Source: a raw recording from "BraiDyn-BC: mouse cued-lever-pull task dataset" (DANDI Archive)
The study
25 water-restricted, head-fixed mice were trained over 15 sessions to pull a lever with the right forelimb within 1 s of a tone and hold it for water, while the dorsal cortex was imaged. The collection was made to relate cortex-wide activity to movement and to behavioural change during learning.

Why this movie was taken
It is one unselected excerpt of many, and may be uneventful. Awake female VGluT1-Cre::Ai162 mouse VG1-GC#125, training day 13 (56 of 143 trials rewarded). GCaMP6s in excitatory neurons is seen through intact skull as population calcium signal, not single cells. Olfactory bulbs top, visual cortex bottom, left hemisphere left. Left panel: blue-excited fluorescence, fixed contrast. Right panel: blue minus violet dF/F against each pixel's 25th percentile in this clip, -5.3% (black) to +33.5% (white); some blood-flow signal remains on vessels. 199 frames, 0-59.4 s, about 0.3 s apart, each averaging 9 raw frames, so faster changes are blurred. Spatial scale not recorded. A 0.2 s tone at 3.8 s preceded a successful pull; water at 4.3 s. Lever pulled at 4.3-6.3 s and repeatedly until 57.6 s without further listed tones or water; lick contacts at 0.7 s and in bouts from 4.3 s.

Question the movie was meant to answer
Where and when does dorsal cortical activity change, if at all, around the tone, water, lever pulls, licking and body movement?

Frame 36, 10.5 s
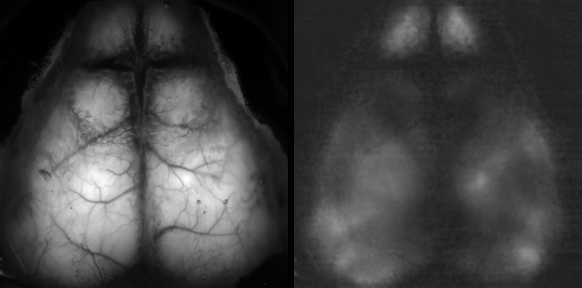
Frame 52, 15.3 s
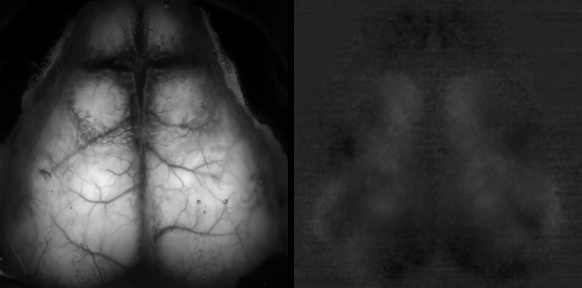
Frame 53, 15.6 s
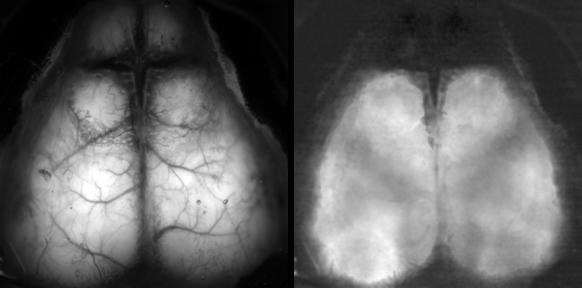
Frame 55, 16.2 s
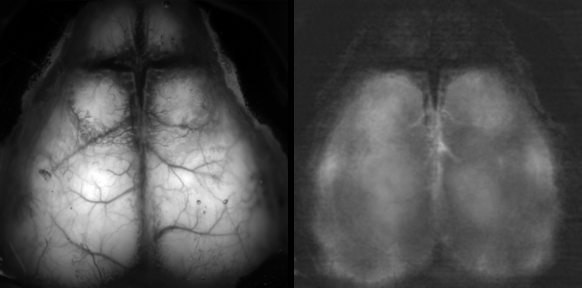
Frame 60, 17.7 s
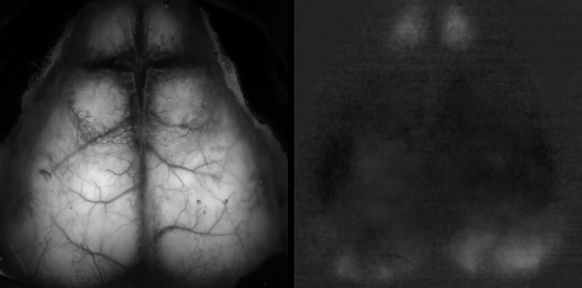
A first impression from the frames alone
Near-synchronous cortex-wide burst from quiet, led in size by left visual cortex. Seen: at 15.3 s cortex is near reference. One 0.3 s sample later both hemispheres are strongly raised, with left visual cortex brightest, although visual cortex is late or weak in most pull waves. Visual signal then falls within 0.6 s, and a patterned limb-area wave follows. Bulbs and surroundings barely change, and raw fluorescence also brightens. Known: GCaMP6s usually decays more slowly, and some GCaMP6 lines show interictal-like events, though mostly anterolateral ones. Inference: a startle or arousal burst, a synchronous discharge with unusual topography, or an ordinary pull burst with a fast artefact added. The pull at 15.7 s falls inside the same sample, so order is unresolved.

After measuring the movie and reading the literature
Brief whole-cortex flash coincides with one lever pull
For about half a second almost the whole top of one mouse's brain lit up at once during a single lever pull; similarly brief but differently shaped flashes occurred in the same mouse on two other days, none within a second of a pull, and their cause is untested.

The observation holds; its cause does not follow from these data. Full-rate blue and violet traces, LFP, pupil and video were not available.

Seen: at 15.6 s one event lifted nearly the whole dorsal cortex from 0.8 to 21.6% within one 0.3 s sample, with left visual cortex at 29% and right at 18%. It is the largest step in the clip. Motion, saturation, stray light and an implied violet step do not explain it. Averaging nine raw frames could hide a fast spread inside the sample, so synchrony is shown only to 0.3 s; excerpting and the clip baseline could not create a one-frame step.

It is not a typical pull response. Eleven ordinary pulls under the same averaging stay at 10% or less in their first three frames. Subtracting their mean leaves a transient 0.55 s wide, against leave-one-out residuals of 7.4% or less for those pulls. The fast visual fall followed by a limb-area wave then fits two overlapping signals. That is an inference: unsubtracted, the event is 1.01 s wide.

The same mouse had 5 brief, tall cortex-wide events on day 11 and 11 on day 8. None of the 16 is within a second of a pull, so a pull is not needed for them, but pulls were rare and the separation is weak statistically (P = 0.23 and 0.05). Four of the 16 are near tones. A different resting mouse had four smaller ones; two busily pulling mice had none.

Several results count against joining the 15.6 s event to that group. Left visual cortex leads in 0 of those 16, all of which are led by M2 or lateral cortex. In the main movie both tall events, 2 of 2, sit at pulls. The low load reading says little, because the pull began late in its 2 s bin. A startle or unusual pull burst therefore keeps about 30%; the composite reading has about 60%.

For the 16 other events, quiet-wake synchrony and interictal-like activity both remain open. The nearest paper opened, PMC5604087, describes brief, large, bilateral, mostly anterolateral events in other GCaMP6 lines, confirmed by LFP. What is left as new is only that similar-looking events occur in one VGluT1-Cre::Ai162 mouse, plus one event with an unusual visual lead. The source says its animals showed no such activity, citing a figure not available here; this mouse merits a recheck at 30 Hz by the authors' criterion, not a claim of contradiction.

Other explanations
1. Startle, arousal or unusual pull burst, about 30%. For: pull at 15.7 s; 2 of 2 tall main-movie events sit at pulls (by chance within 1 s P = 0.52, so uninformative). Against: 11 other pulls do not do this; bulbs flat. The low load (0.3 over 14-16 s) is weak evidence, because the pull began 1.7 s into that 2 s bin. Not excluded.

2. Ordinary front-to-back pull wave compressed by averaging, about 7%. Against: 11 pulls under the same averaging stay at 10.0% or less in their first three frames, and visual cortex peaks 1.2-1.5 s late. Averaging could hide a fast spread within the sample, so 'synchronous' means within 0.3 s only.

3. Optical, motion, splice, baseline or haemodynamic artefact, about 3%. Against: a check and 21 checks. The 25th-percentile baseline of this clip scales amplitude but cannot make a one-frame step. Violet was inferred, not seen.

4. Interictal-like event, within the best reading, about 20% overall. For: over 10% dF/F, brief, bilateral; the other 16 are led by M2 or lateral cortex in 16 of 16; about 1 s spacing at 1.5-8.7 s on day 8. Against: f53 is led by visual cortex; a resting mouse has 4 of the same width; a Slc17a7-Cre;Ai95 mouse was negative in PMC5604087.

5. Quiet-wake or drowsy synchrony, within the best reading, about 40% overall. For: events in a resting mouse and in sessions with few pulls; none in two busy pullers. Against: prominence up to 27% in this mouse against 17% or less for the resting mouse's brief events; f53 came amid repeated pulling and licking.

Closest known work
PMC5604087 (opened in passages), nearest: interictal-like events in GCaMP6 lines. Same: over 10% dF/F, brief, bilateral, spontaneous, short-tall cluster in prominence-width plots, mostly anterolateral. Differs: other lines (chiefly Emx1-Cre;Ai93, also Ai94), LFP-confirmed, visual cortex usually weak. Left as new: only that visually similar brief events occur in one VGluT1-Cre::Ai162 mouse, and one left-visual-led event at a pull; identity unproven.

PMC12307678 (opened in passages): source; same line and task; says such events were not seen.

PMC5550430 (abstract only): drug-induced focal visual-cortex events in awake mice; same area, different cause.

PMC6086366: tried from memory, not in the open collection; a lead only.

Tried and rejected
Rejected: saturation, motion, implied violet step and stray light as causes; a shared spatial template (best whole-map r 0.56, and -0.37 to 0.32 against the residual); left-visual lean as a general feature (mean left minus right 1.7 points, variable sign). Withdrawn from my first version: the load sensor as real evidence against startle; independence from pulls as established (P = 0.23 and 0.05); 75% for the composite reading. Came out against the reading: f53 fails the 0.75 s width filter unsubtracted; 0 of 16 share its map; 2 of 2 tall main-movie events are at pulls. Some brief events fall near tones (day 11 25.2 s at the tone, 51.6 s 0.7 s after; day 8 8.7 s and 58.2 s), so 'spontaneous' is not shown for 4 of 16. No formal cluster test was run. Part of a check was cut off and redone in a check.

